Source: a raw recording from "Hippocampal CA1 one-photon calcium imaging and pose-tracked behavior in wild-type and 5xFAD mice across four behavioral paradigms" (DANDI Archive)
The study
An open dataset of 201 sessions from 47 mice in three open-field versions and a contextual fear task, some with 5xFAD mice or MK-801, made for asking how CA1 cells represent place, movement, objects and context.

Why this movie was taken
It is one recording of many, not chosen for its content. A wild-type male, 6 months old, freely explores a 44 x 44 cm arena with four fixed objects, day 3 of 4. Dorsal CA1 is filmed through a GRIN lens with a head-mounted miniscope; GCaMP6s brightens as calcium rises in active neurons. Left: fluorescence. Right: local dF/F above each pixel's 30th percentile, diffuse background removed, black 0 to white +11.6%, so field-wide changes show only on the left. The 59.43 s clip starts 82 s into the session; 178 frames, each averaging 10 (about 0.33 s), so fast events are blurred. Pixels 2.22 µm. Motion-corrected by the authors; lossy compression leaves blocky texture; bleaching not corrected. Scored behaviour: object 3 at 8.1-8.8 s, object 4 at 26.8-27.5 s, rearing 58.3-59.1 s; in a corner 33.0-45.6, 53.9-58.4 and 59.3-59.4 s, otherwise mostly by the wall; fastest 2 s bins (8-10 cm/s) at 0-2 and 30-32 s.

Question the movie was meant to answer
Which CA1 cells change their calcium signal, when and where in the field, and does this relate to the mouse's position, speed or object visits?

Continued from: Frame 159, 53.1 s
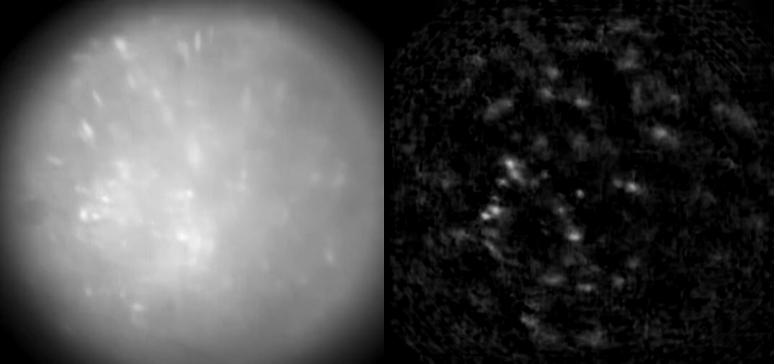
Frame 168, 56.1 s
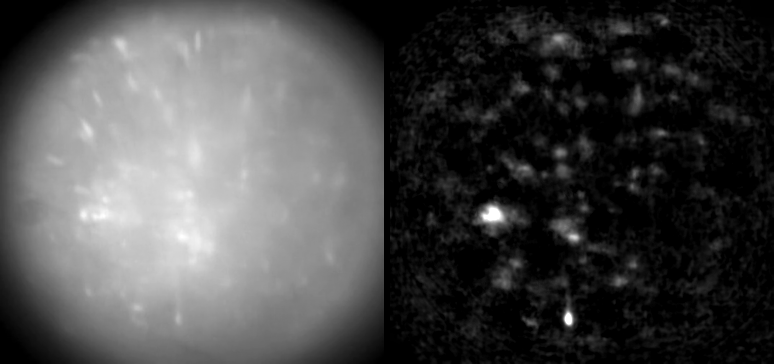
Two CA1 cells come to dominate while the elongated upper flank pair winds down. A cell low in the field, not evident at 53.7 s, appears faintly at 54.1 s, is compact by 54.4 s and intense from 54.7 s, suggesting repeated spikes or bursts. A thin process running from it toward the centre brightens with it from 54.1-54.4 s, also in raw fluorescence, and weakens by 56.1 s although the soma is still near its peak. A faint line lies in the same place from the start of the movie, while the cell is silent, so this is not only soma light stretched by the lens. It may be a dendrite carrying calcium from back-propagating spikes or local input, and its faster fall would suit a thin process that clears calcium quickly. A soft arch at its far end, strongest around 54.1 s, fades as the soma brightens and may be neuropil that adds to the line's early signal.

The lower flank cluster first gains lobes, then one core surges between 54.4 and 55.7 s and holds, probably one cell outfiring its neighbours. The soma below the centre persists.

The lower cell rises just after corner entry at 53.9 s and the flank surge follows about a second later. Corner-related input could recruit both, but one entry cannot establish place coding.

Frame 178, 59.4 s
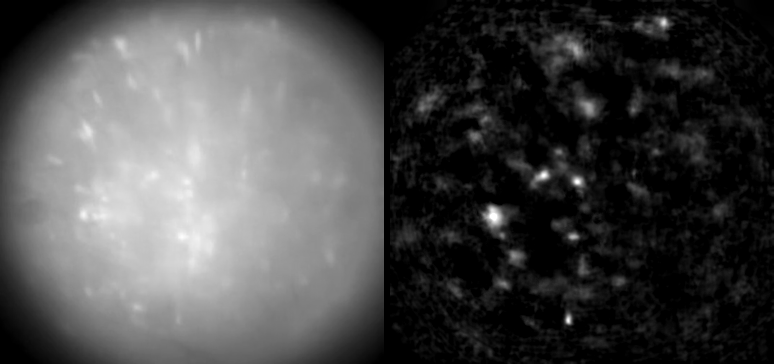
A new pair near the field centre joins the two dominant CA1 cells, which weaken but stay among the brightest, around the time the mouse rears. The lower cell loses about half its peak raw signal by 59.4 s, whereas its thin process had already faded by 56.4-56.8 s, while the soma was still strong; a process that clears calcium faster, or a separate source, could explain this. The flank core falls by about a third and still leads at 59.4 s. The soma below the centre weakens, and a softer one below the flank core rises from 57.1 s. Firing in the older cells may be tapering off, although slow indicator decay could contribute. The lower cell starts to decline before the mouse leaves the corner at 58.4 s, so corner occupancy alone does not sustain it.

The first soma of the pair rises from 57.1 s and is clear by 57.4-57.8 s, before rearing starts at 58.3 s, so rearing did not trigger it. It is the soma that flared at 43.6 s, also during a corner stay, so input tied to corners is possible, but two events cannot test it. Its neighbour emerges by 58.4 s and strengthens to 59.4 s, as does a softer source farther up, probably a defocused cell. Rearing, leaving the corner or shared input could drive these later rises, but a single rear cannot distinguish them.

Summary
CA1 pyramidal cells fire sparsely under excitatory drive and local inhibition; firing admits calcium, which GCaMP6s reports with a lag of up to seconds. Over the minute, a small active set kept changing, mostly in the region between one flank and the field centre, but some cells came back.

A few scattered cells were active at 0 s. A coordinated rise at 3.4-4.4 s recruited many more; a central pair, one lobe active from 3 s and the other from 6.7 s, held a plateau to about 11.4 s. Another set rose at 14-15 s. Activity lay outside the centre at 22.8 s, then returned, with a strong central cell at 29.5 s that faded during the fast run.

During the long corner stay, cells beyond the centre joined at 33-35 s. A regional surge at 36.6-37.3 s then re-engaged the strongest source, a flank soma and the central pair from the opening seconds. Recruitment widened again at 47.0-47.7 s, two cells led at 56.1 s, and a central pair joined them by 59.4 s. Slow falls (median half-decay near 5 s) mix indicator decay with possible continued firing, so spike timing after a rise is uncertain.

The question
Partly. The movie shows which sources change, when and where: compare 0.0, 6.7, 13.4, 29.9, 38.9 and 59.4 s. Blurring and overlap limit assignment to single cells; tissue movement was under about 1 µm and sharpness was steady, so shifts explain little.

It does not establish a behavioural relation. The central pair rose by 7.4 s, before object 3, and no strong new source appeared during object 4. The cell bright at 29.5 s rose before the 30-32 s fast bin and fell within it, arguing against simple speed tuning. Activity turned over within one corner stay (34.9-43.0 s), and the same subgroup fired by the wall at 4-12 s and in the corner at 37-42 s, so occupancy alone is insufficient. Place coding remains possible; it needs position traces and repeated passes.

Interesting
1. A small subgroup recurred. The strongest source, a flank soma and the central pair were active at 4-12 s and again at 37-42 s, with the pair's second lobe late both times; one lobe fired a third time at 47.7 s. Identity is fairly certain, because positions match closely; shared input or mutual connections are a guess. Across all sources the two periods overlap no more than chance, so only these cells repeat. Test with cell extraction across the session, counting repeats against time-shifted data, and with position and field potential.

2. Sources rose together at 3.4-4.4, 36.6-37.3 and 47.0-47.7 s, each spread over up to a second. The rises are certain; the cause is not. Shared input or network bursts at rest are possible, the second with the mouse nearly still. Virally expressed GCaMP can also cause slow, confined calcium waves in CA1, 200-300 µm wide and moving 5-25 µm/s (PMC11265795). No travelling front was evident here, but handovers between neighbours (38.9-43.0 s, 50.0-53.1 s) warrant the check. Test with full-rate frames, onset maps, field-potential recording and lower or sparser expression.

3. A thin process brightened with the lower cell (54.1-55.7 s) but faded first. A faint line lay there beforehand, so lens stretching alone is unlikely; it may be a dendrite, though overlapping neuropil is possible. Confidence is low to moderate. Test with two-photon imaging of sparsely labelled cells, and check whether the shape recurs whenever this cell fires.

